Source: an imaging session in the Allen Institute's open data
# Somatostatin cells in V1 single out a patch moving forward against backward flow

When a mouse walks straight ahead, the scene beside it streams from front to back. Anything that crosses that stream from back to front must be moving by itself. In the mouse described here, about half of the somatostatin (Sst) inhibitory cells sampled in primary visual cortex were selective for just this arrangement. They barely responded to a screen of dots flowing backward, and responded weakly to a small patch of dots moving forward. The two together drove them strongly, even while the animal stood still. Swapping the two directions removed the effect.

This is unexpected in a cell type known for preferring large, uniform patterns. It was also rare in a neighbouring area, where Sst cells watching an overlapping part of the screen mainly followed the direction of the background.

## The cells and the experiment

Sst cells inhibit the dendrites of pyramidal cells. Other work shows that in the upper cortical layers they pool excitation from surrounding pyramidal cells, through synapses that strengthen with repeated firing. They help suppress responses to large stimuli, and are themselves inhibited by another class of interneuron, the VIP cells (reviewed by Yavorska and Wehr, 2016).

One 17-week-old male mouse, with the calcium indicator GCaMP6f in its Sst cells, watched a screen for 69 minutes. It was head-fixed, had no task and could run on a wheel, which did not affect the display. Two-photon imaging followed 131 cells: 23 in primary visual cortex (V1), 28 in the lateromedial area (LM), 48 in the posteromedial area (PM) and 32 in the rostrolateral area (RL). Each area was sampled at one site 400 µm wide, at two depths, 149–189 µm and 276–293 µm.

After small mapping stimuli and full-screen gratings came 2,024 one-second displays of bright moving dots on black, half a second apart. A display held a central patch (an estimated 15–25° across), a full-screen background, or both moving in different directions. There were 92 conditions, differing in direction and in coherence, the share of dots that moved together. The mouse ran on 17% of these trials. Directions are named by the usual convention for this apparatus.

The V1 and LM sites looked at or near the patch. Their receptive fields, the parts of the screen that drove each cell, typically lay 10–15° from its centre and were 18° and 30° wide. The few PM cells that could be mapped looked about 34° behind it, and the few RL cells about 17° below it.

A response here is the percentage rise in fluorescence 0.3–1 s after a stimulus began. Dot responses are for the resting mouse unless running is mentioned.

## 1. V1 cells need both motions, the right way round

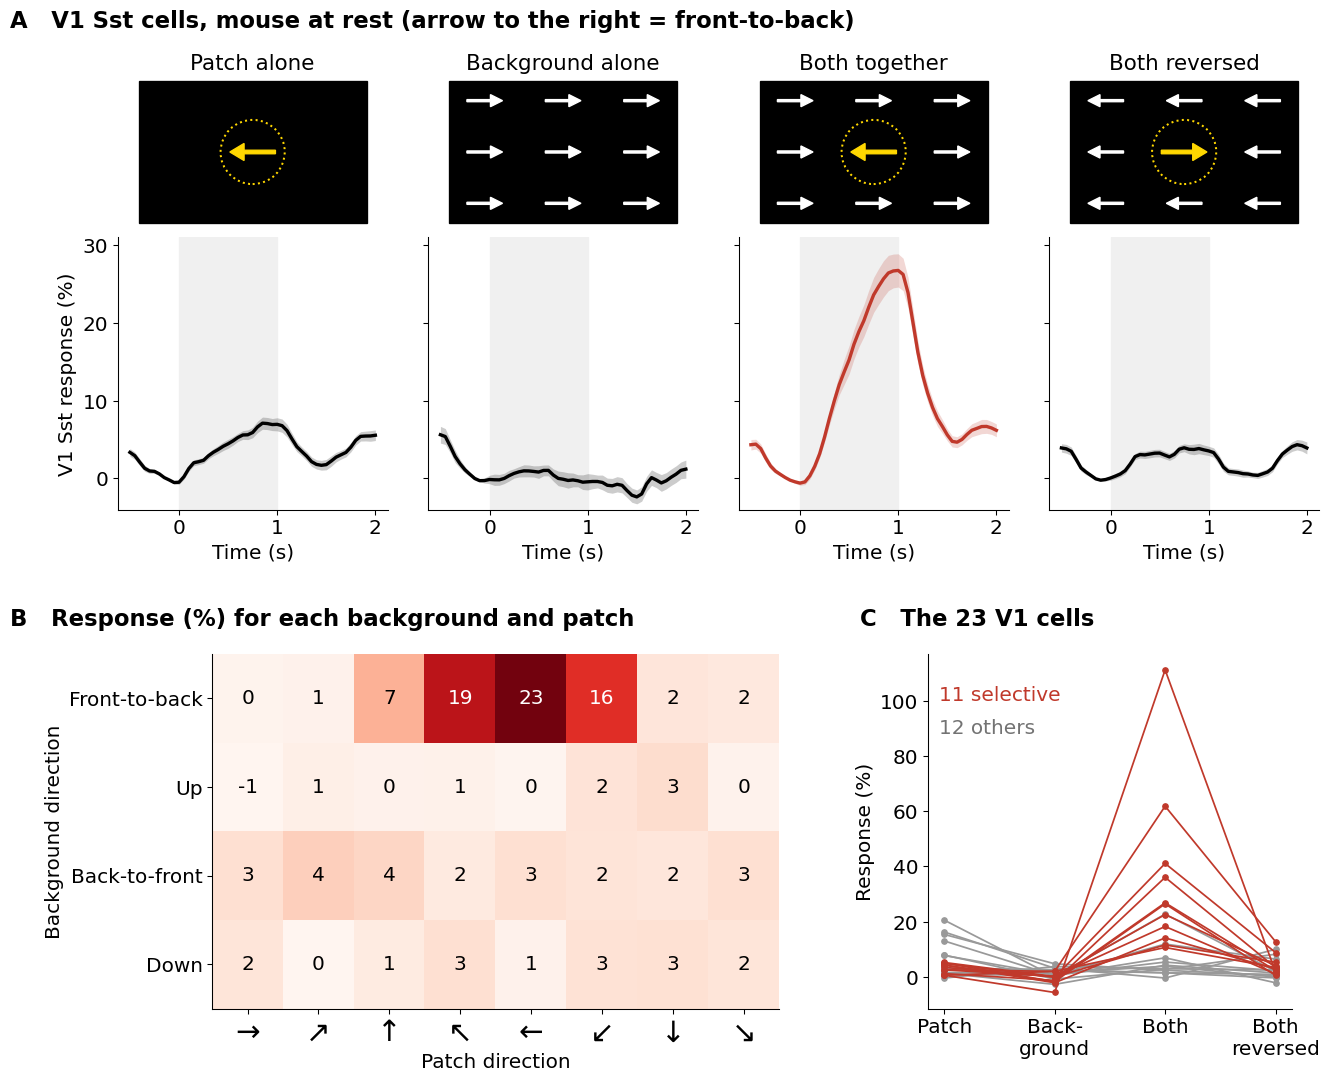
*V1 responses to fully coherent dots. Grey marks the stimulus and bands show standard errors. Yellow only identifies the patch in the drawings.*

Call a front-to-back background with a patch moving forward, or within 45° of forward, "counterflow". Fully coherent counterflow raised the V1 cells by 19% on average (95% interval 16–23%, 48 trials). The patch alone gave 5.4% and the background alone 0.4%, so the pair produced more than three times the sum of its parts.

Disagreement between patch and background was not enough. The reversed pair gave 3.4%, and opposed vertical motions gave about 2%. Against the backward-flowing background, the response grew with the angle between the two motions: 1% at 45°, 4% at 90°, 17% at 135° and 23% at 180°.

Eleven of the 23 V1 cells were selective. Each responded more to counterflow than to the lone patch, to near-uniform backward flow, or to the same patch on other backgrounds. These cells averaged 35% for counterflow, 3% for the patch and about zero for the background. They lay at both depths and up to about 400 µm apart. Only two LM cells met the same standard, and none in PM or RL, though those two sites largely missed the patch. No cell in any area met it for any of the other three opposed pairs.

The preference was dependable. The three counterflow conditions ranked top of all 92 in the first half of the trials, and again in the second. On 85% of single counterflow trials, the population exceeded a level that other coherent backgrounds reached only 5% of the time.

Behaviour does not explain it. The mouse was still, and its pupil constricted much as it did for other full-screen dots. Backward flow made the eye drift slightly, but just as much without the opposing patch. The selectivity also survived subtracting all the glow from surrounding tissue. Cells did differ greatly in strength: without the three strongest, the average was 12%, still twice the lone-patch response.

The likeliest mechanism is that these Sst cells pool from pyramidal cells that already share the bias. Horizontal motion is known to be treated unevenly in mouse vision. Upper-layer V1 cells favour front-to-back motion, partly through input from the retina (see Rasmussen et al., 2020), and VIP cells respond strongly to front-to-back gratings, though only faint ones (Millman et al., 2020). One guess is that backward flow recruits VIP cells that hold Sst cells down, and that a forward patch lifts this brake locally. Another is that the signal arrives indirectly from the superior colliculus, where excitatory cells are boosted by an oppositely moving surround (Barchini et al., 2018). None of these cells was recorded here.

A simpler rival remains open. In counterflow, dots pull apart at the rear edge of the patch and collide at its front edge, and the cells might prefer pulling apart. Three selective cells lay slightly ahead of the patch centre in the visual map, which argues weakly against this. The site barely sampled the front edge, however.

## 2. The counterflow signal builds slowly and needs clean motion

The V1 response separated from the response to near-uniform flow about 0.2 s after onset. It reached half its final height at about 0.45 s and kept climbing until the dots vanished, peaking at 27%. Strengthening synapses would produce such a ramp, although the calcium indicator also slows the signal.

Noise weakened it sharply. With 60% of the dots moving coherently in both regions, the response was 6.6%, a third of its full size and not far above the 3% evoked by incoherent dots. A cell that needs two inputs at once should behave this way, since weakening both costs it twice.

The selectivity did not have to be learned during the session. The first three counterflow trials, two of them during running, gave 54–68%. Other early full-screen displays gave about 20% or less, except the very first, a reversed pair that ended two minutes of darkness and gave 50%. Resting counterflow responses then shrank, from 25% in the first third of the 50-minute dot sequence to 12% in the last. V1's response to the lone patch also halved, and the selective cells dimmed by about a fifth on average. The decline is therefore probably a general mix of adaptation, falling alertness and drifting focus, and it gives no evidence of learning about counterflow.

## 3. LM cells follow the direction of the background

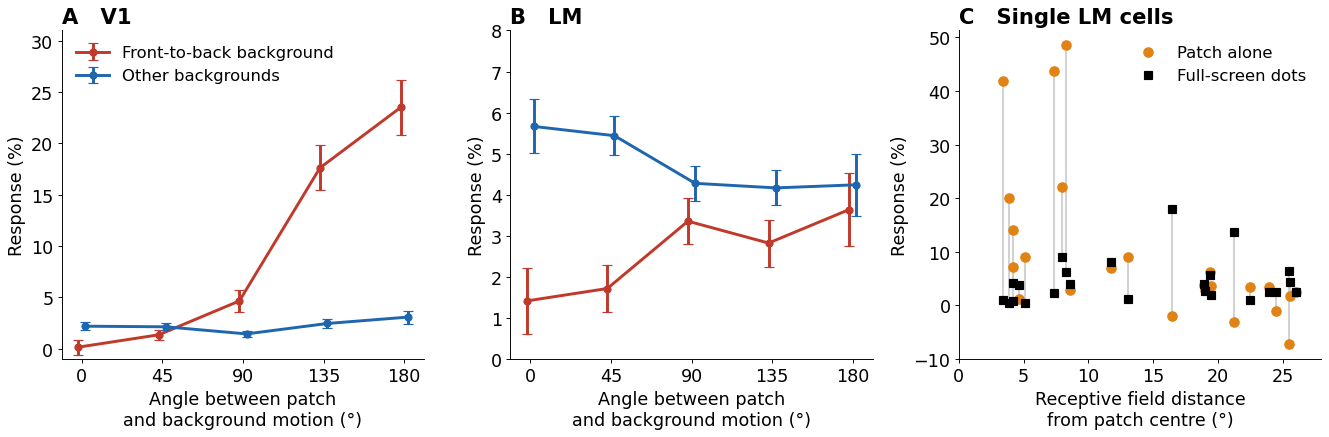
*A and B: population responses as the patch turns away from the background direction; note the different scales. C: each pair of joined points is one LM cell. B and C omit trials after a lone patch, whose response lingers in LM.*

LM cells mainly reported where the background was going. Eighteen of 28 were tuned to its direction. Nine preferred downward motion, six back-to-front, two upward and only one front-to-back. On trials not used to find the preference, they gave 11% for the preferred direction and 2.6% for its opposite. Single-trial LM activity identified which of four backgrounds was showing 65% of the time, against 25% by chance. V1 managed 45%, RL 39% and PM 32%.

A disagreeing patch changed LM only slightly. Across the three backgrounds that drove it best, the response was 5.5% when the two motions lay within 45° of each other and 4.2% when they were 135–180° apart. The drop also appeared during running, but was not detectable at 60% coherence. On LM's weakest background, front-to-back, a forward patch instead raised the response, from 1.6% to 3.1%.

This fits simple pooling. A cell that sums similarly tuned inputs over a wide region loses a little drive when part of that region turns away from its preferred direction, and gains a little when part turns towards it. One genetic cell class can thus carry quite different signals at two sites, presumably because it samples different excitatory populations.

## 4. LM cells aimed at the patch prefer it to the whole screen

Ten LM cells had receptive fields centred within 10° of the patch centre. They responded with 21% to the lone patch and only about 3% to full-screen dots, although the full screen also covered their receptive fields. Eight of the ten favoured the patch, and the preference appeared at both depths. The 14 mapped cells that looked further away had no consistent preference, averaging about 2% against 5%. V1 on average also favoured the lone patch, by 4.9% to 2.4%.

Sst cells can therefore be strongly held back by a surround. Dipoppa et al. (2018) found that V1 Sst cells prefer small gratings only when these are well centred on the receptive field, and the LM cells here follow the same rule with dots. The probable cause is that a wide stimulus suppresses the pyramidal cells that feed them.

Brightness complicates this reading. Full-screen dots delivered far more light: the pupil shrank in area by about 20% during them, and grew by about 50% during the lone patch. Some of the suppression may begin with light adaptation in the retina.

## 5. Gratings drive the cells far harder than wide dots

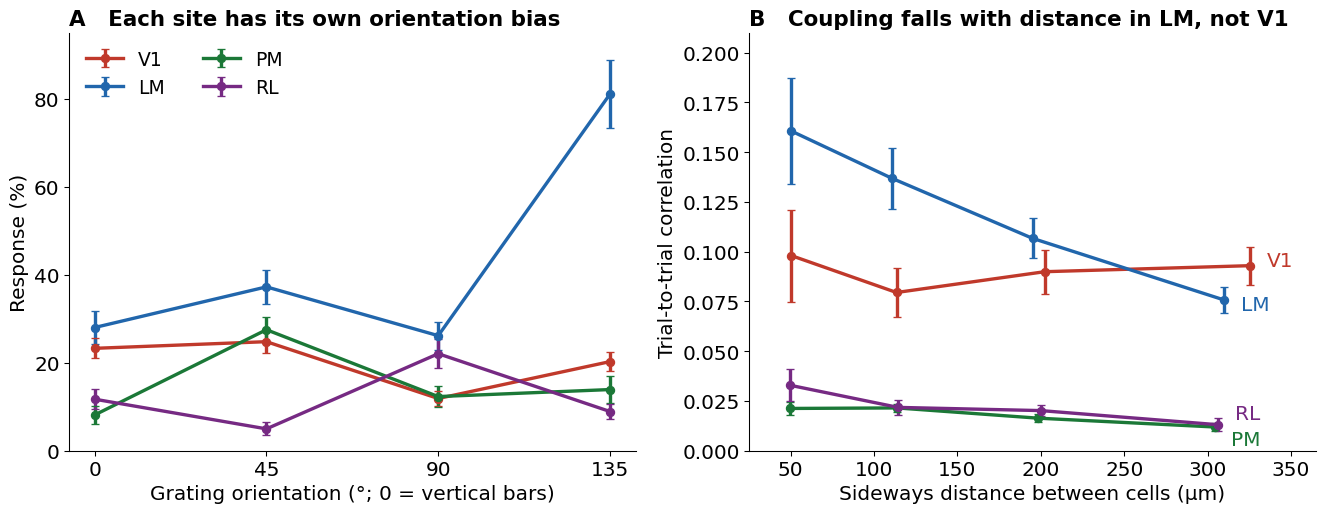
*A: mean responses to full-screen gratings. B: how closely pairs of cells fluctuated together between repeats of the same dot display.*

Weak responses to wide dots did not mean unresponsive cells. With the mouse running in both cases, gratings raised the 131 cells by 21% on average, and full-screen dots other than counterflow by 1.5%. Gratings were the stronger stimulus for 124 cells, though they also came earlier and on a grey screen. At rest, full-screen dots reliably excited 42 cells under the strictest correction for surrounding glow; with a milder one, most cells showed a faint response.

Each site also had an orientation bias. LM gave 81% for one oblique orientation and 26–37% for the other three. PM preferred the opposite oblique, at about 28% against 8–14%. RL preferred horizontal bars, at 22% against 5–12%, while horizontal bars were V1's weakest stimulus. These biases held in both halves of the 80 grating trials. They were majorities at best: 10 of 23 tuned cells in LM, 13 of 26 in PM and 13 of 21 in RL shared their site's preference.

A plausible explanation is that long bars drive similarly tuned pyramidal cells together over a wide region, which is what a pooling cell needs. Scattered dots may not. Pooling would also expose any orientation bias in the local population. With one site per area, a bias could belong to the area or to that part of the visual field.

Outright suppression was rare. Only four cells reliably dimmed during full-screen dots, by about 1–2%. They peaked around the end of the dark gaps, so they may be responding to the dots' disappearance. Gratings suppressed one cell, or nine under the strictest correction. Calcium imaging easily misses inhibition of a cell that is already quiet.

## 6. Shared fluctuations follow distance in LM and preference in V1

Cells varied together from trial to trial, beyond what the stimulus, pupil size and eye position explained. In LM the correlation was 0.16 for cells less than 75 µm apart sideways, and 0.08 for cells more than 250 µm apart. In V1 it was flat over the same range, at 0.10 and 0.09. Both patterns survived full subtraction of the surrounding glow. The weakly driven PM and RL cells correlated at only about 0.02.

Depth made a modest difference. Pairs at the same depth and at different depths correlated at 0.12 and 0.10 in LM, and at 0.10 and 0.07 in V1. Pairs spanning V1 and LM correlated at 0.06.

The likely source is shared excitatory input. LM's fall-off came mostly from lone-patch trials, when neighbouring cells shared a strong, local drive. During full-screen dots it ran only from 0.09 to 0.06. In V1 the 11 counterflow cells were closely coupled, at 0.22, as expected if they draw on a common source. The other 12, several of them faint, correlated at only 0.04.

## 7. Running amplifies the patch, and the gain varies with eye position

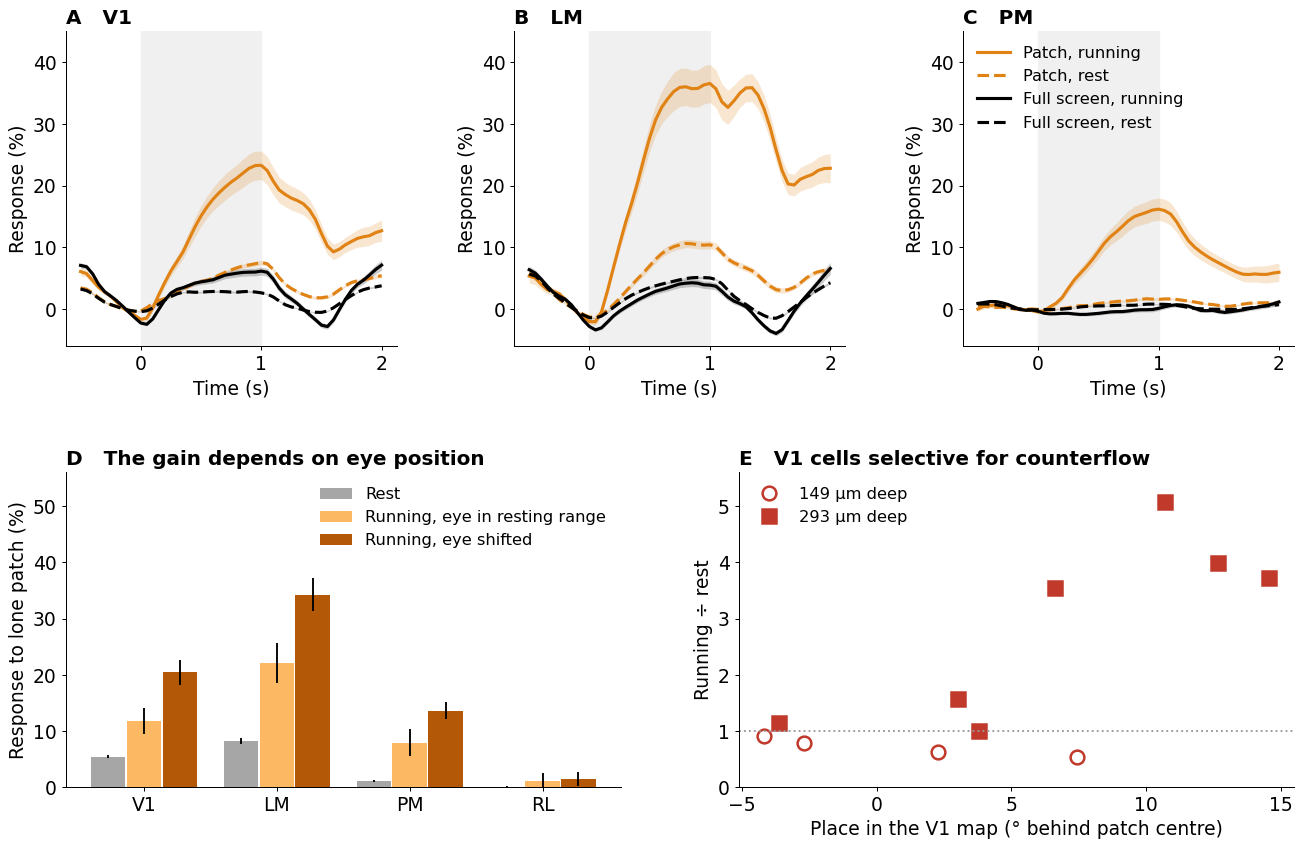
*A–C: responses during running and rest, leaving out counterflow. D: lone-patch responses split by eye position. E: each symbol is one counterflow-selective V1 cell.*

Running did not scale all responses alike. It raised the lone-patch response from 5% to 18% in V1, from 8% to 30% in LM and from 1% to 12% in PM. RL hardly responded to the patch in either state. Responses to full-screen dots changed much less: from 2.8% to 5.0% in V1, from 4.0% to 3.0% in LM, and from 0.6% to about zero in PM.

Single cells showed the same split. Running increased the patch response in 68 cells and reduced it in 6, or 48 and 7 under the strictest correction for surrounding glow. For full-screen dots, 21 cells gained and 22 lost. Running also raised activity in the gaps between stimuli in 71 cells and lowered it in 10, so cells were more active overall even when their response to wide dots did not grow.

Earlier work found that running excites Sst cells during visual stimulation (Pakan et al., 2016), especially with large gratings (Dipoppa et al., 2018). With dots on black, the small stimulus benefited most.

The gain was larger when the eye shifted sideways, as it often did during running. On 16 running trials with the eye still within its resting horizontal range, patch responses were 12% in V1, 22% in LM and 8% in PM. On 32 trials with the eye shifted, they were 20%, 34% and 14%. A forward turn of the eye would bring the patch closer to receptive fields that normally lie behind it, as PM's do. But cells looking at or ahead of the patch centre also gained on those trials, so the shift may partly just mark higher arousal. More light also entered the pupil, which was about 2.6 times larger in area during running.

The counterflow cells give better evidence that gaze matters. V1's average counterflow response rose from 19% to 33% during running, but very unevenly. Four deep cells, mapping 7–15° behind the patch centre, responded 3.6 to 5.1 times more strongly. The other seven changed by factors of 0.5 to 1.6, and none of the four shallow cells gained, even one that mapped equally far back. This rests on only 13 running trials. Even at rest, though, eye position predicted which end of the V1 site responded more (rank correlation 0.61 over 48 trials). The counterflow signal may occupy a small region of the cortical map that slides with gaze. What looks like one cell's sensitivity to running could partly reflect where it sits in that map.

## What this suggests about the circuit

In this mouse, Sst cells did more than measure how much of the screen was stimulated. Their activity depended on the kind of pattern, its position, and the relation between local and background motion. The clearest case was a group of V1 cells tuned to forward motion inside backward flow, a preference that needed no running.

Its purpose is a guess. The inhibition could quieten cells that represent the background, helping an independently moving object stand out. It could equally restrain a strong pyramidal response to that object. Telling these apart requires recording the pyramidal cells. Moving the patch across the receptive fields would show whether the cells detect the object or only one of its edges. Until then, the finding rests on 11 cells at one site in one animal.

